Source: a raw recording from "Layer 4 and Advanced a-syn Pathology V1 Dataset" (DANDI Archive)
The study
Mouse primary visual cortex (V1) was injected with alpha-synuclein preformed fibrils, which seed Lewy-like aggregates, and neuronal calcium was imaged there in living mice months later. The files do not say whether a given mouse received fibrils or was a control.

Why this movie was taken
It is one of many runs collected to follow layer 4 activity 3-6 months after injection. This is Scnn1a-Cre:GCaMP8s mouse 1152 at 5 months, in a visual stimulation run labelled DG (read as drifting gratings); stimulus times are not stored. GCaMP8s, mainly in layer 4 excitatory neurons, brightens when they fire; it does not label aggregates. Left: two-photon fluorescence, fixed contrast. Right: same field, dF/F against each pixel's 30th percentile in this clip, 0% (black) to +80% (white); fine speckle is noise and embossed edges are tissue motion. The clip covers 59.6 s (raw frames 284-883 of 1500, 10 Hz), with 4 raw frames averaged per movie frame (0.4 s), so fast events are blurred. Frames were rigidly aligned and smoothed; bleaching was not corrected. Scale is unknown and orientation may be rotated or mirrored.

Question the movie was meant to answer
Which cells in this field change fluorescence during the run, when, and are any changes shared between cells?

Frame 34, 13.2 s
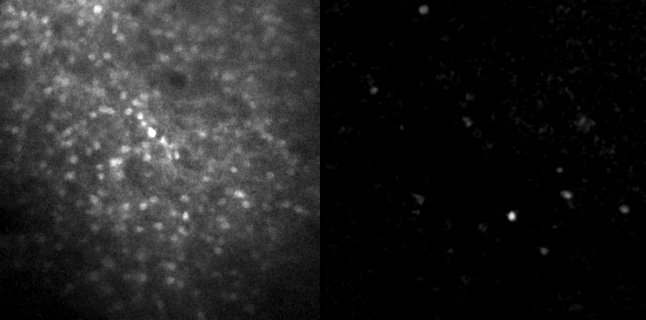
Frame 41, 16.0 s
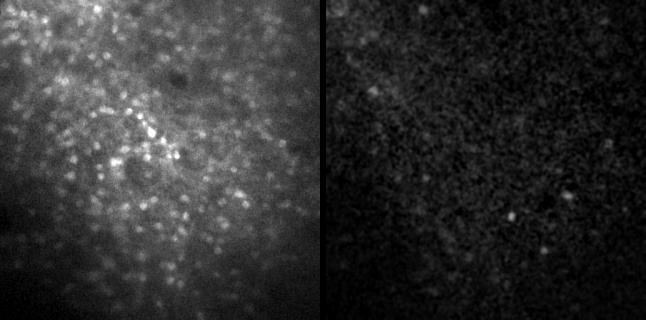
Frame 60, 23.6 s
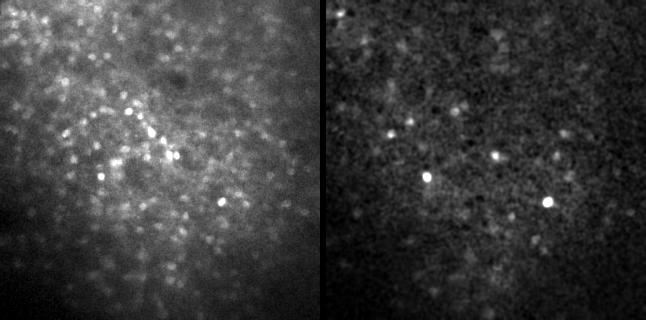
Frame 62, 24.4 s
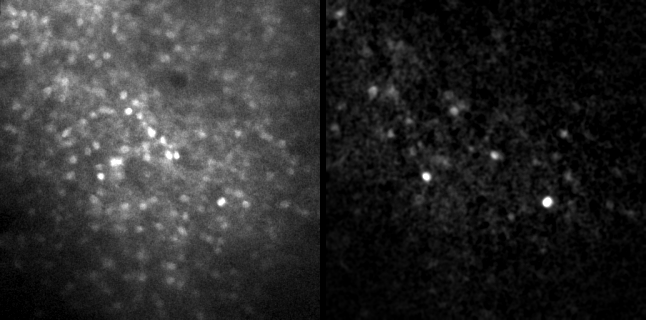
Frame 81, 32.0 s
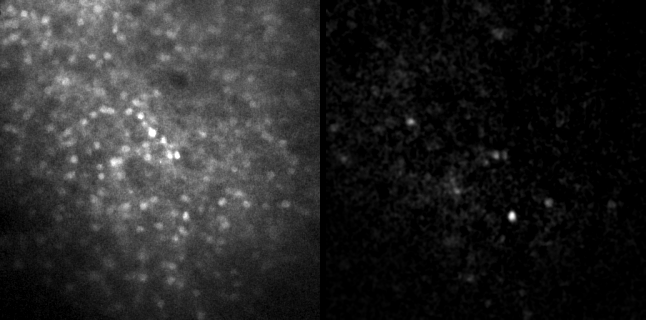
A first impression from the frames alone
A neuron that often fires alone and goes silent during the largest population rises. The frames show this soma as almost the only strongly active cell at 13.2-13.6 s and 34.0 s, when the neuropil is near or below baseline. When the field is up at 3.2, 38.8 and 47.2-47.6 s, the same position is one of the darkest soma-sized spots. It is not strictly anti-phase, because it is also bright at 12.0, 27.2 and 51.6 s. V1 neurons are known to differ widely in how strongly they follow the population ('soloists' and 'choristers'). Inference: this cell may have weak population coupling, or be suppressed by network inhibition during the shared events. Narrow tuning to a stimulus that drives few other cells would look the same.

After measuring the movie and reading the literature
A neuron only weakly tied to its neighbours
One mouse visual cortex neuron fires in seconds-long bouts whose overall level barely tracks its neighbours, and its apparent silence during large group events happens no more often than chance would give.

A neuron in visual cortex can follow its neighbours, ignore them or oppose them. The first reader picked a cell that seemed to shine when the field was quiet and go dark when it lit up. Those frames are accurately described. At 13.2 and 34.0 s this soma (x=185, y=216) is the strongest of 255 while neuropil is slightly below baseline; at 3.2, 38.8 and 47.2-47.6 s it is at rest while neuropil is 7-14% up. Motion, focus and saturation do not explain it.

The rule drawn from them fails. The cell is silent at 1 of the 3 largest neuropil rises and 4 of the 8 largest, as time-shifted copies of its trace are (1.6 and 4.3). With rises ranked by somata it is low in 2 of the top 3, so the choice of ranking matters at these small numbers. It is the only strongly active soma in 16 of 150 frames, more than any other, but chance gives this often enough (p=0.12), because it is on 47% of the time.

What remains is weak coupling of its slow level: 0.03, lowest of 24 large-amplitude cells. That claim is narrow. Fourteen of the 24 lie within their own shift null, and this cell's null is wide enough (-0.34 to 0.36) to hide a typical coupling of 0.26. Its frame-to-frame changes do follow the population (0.28, p=0.008), though this fades with stronger neuropil correction, to 0.17 (p=0.06) at full subtraction. It was also chosen for looking extreme. It is neither shown to be independent nor shown to be opposed.

The dark spots need no inhibition. The soma adds no activity of its own while neuropil brightens around it, and the 30th-percentile baseline of a frequently active cell deepens the contrast; a lower baseline shrinks but does not remove it. While off, its fluorescence still rises with neuropil, at slope 0.94 or 0.90 according to how off frames are chosen; the second is lower than in 93% of quiet somata. Inhibition below silent firing cannot be seen with GCaMP and is not excluded.

Weakly coupled, strongly active cells appear in four of five other movies. This cell could not be followed: one same-mouse movie shows another field, the other overlaps with no matching soma. Averaging does not produce the effect; the 60 s excerpt might.

Such diversity is established, including in two-photon recordings of mouse visual cortex during gratings (PMC7224697). The record has no analysis and no paper was found. Cause is untested: stimulus, behaviour and injection records are missing. This is one ordinary example, seen for one minute.

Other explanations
1. A short-clip sampling effect: ordinary coupling hidden by about seven bouts. About 25%. For: the wide null, the thirds and the positive fast coupling above. Against: lowest level coupling of 24.

2. Narrow tuning to a stimulus few imaged cells share. About 40% as a cause of weak coupling, and compatible with the main reading. Against: upcrossings at 9.2, 22.0, 26.4, 40.0, 41.2, 50.8, 56.4 s show no evident period, and a population rhythm near 3.9 s is not significant (p=0.13). Untestable without stimulus times.

3. Suppression by network inhibition at shared events. About 7%. Against: no level coupling beyond the null, positive fast coupling, on at 23.6, 28.8 and 54.0 s. When off, soma fluorescence rises with neuropil at slope 0.94, inside the 10-90% range of quiet somata (0.89-1.26) and above 69% of 64 active somata; those frames were chosen on the corrected trace, so the slope is partly circular. In fixed time windows it is 0.90 and only 7% of quiet somata are lower, which goes mildly the other way. GCaMP cannot show suppression below near-zero firing, so this is not excluded.

4. Display artefact. For the dark spots about 80%: a high baseline for a cell on 47% of the time, with neuropil rising around it. It does not explain the bouts, which are in the left panel too.

5. Motion, focus or saturation: under 3%.

6. Fibril pathology: untestable; injection status not given, aggregates not labelled.

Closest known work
Nearest, PMC7224697 (opened in passages): two-photon dF/F of excitatory neurons in awake mouse visual cortex viewing gratings and movies, with a population-coupling distribution plotted over 15,281 neurons and the soloists and choristers of Okun et al. 2015 discussed. Same measure, area and method. Differs: Allen data, far larger, no fibrils. Left as new here: nothing beyond one further example.

PMC13171287 (opened in passages): macaque V1/V4 spikes; soloists couple less to ON-OFF states, on a continuous spectrum, and individual cells can act as soloists on average but choristers at transitions. The last point resembles weak level coupling with positive fast coupling here; species and method differ.

PMC6450901 (abstract only): strongly and weakly coupled neurons coexist in rat motor cortex.

PMC8643497 (opened in passages): striatal fibrils, mouse S1; pairwise correlations raised during whisking. Differs in area, seeding and measure.

Okun et al. 2015 was not found in the search and is known here only as cited by opened papers.

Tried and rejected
- Anti-phase coupling: not found. The same test flags an opposed cell, soma (58,198) in rec_16238919: r=-0.67, and -0.56 uncorrected, lower than every shift; -0.53 after linear detrending. It detects strong opposition only; the target's null is wide.
- Full independence, claimed in my first draft: withdrawn after the derivative test.
- Re-finding the cell: rec_16238927 does not register (0.069 against 0.057 typical). rec_16238919 partly overlaps (0.151 against 0.057), but the nearest detected soma is about 14 px from the predicted place.
- Stimulus periodicity: not significant.
- Negative couplings of two rec_16239177 cells turn to about +0.2 when uncorrected and detrended; not used.
- The drift check failed from a script error in a check and was rerun in a check.
- Processing: 4-frame averaging blurs fast events but cannot make the slow decoupling; binning 2 and 4 times further gives r=0.03 and -0.01, ranks 1 and 2 of 24. Excerpting 600 of 1500 raw frames could produce it. The 30th-percentile baseline deepens the dark spots.

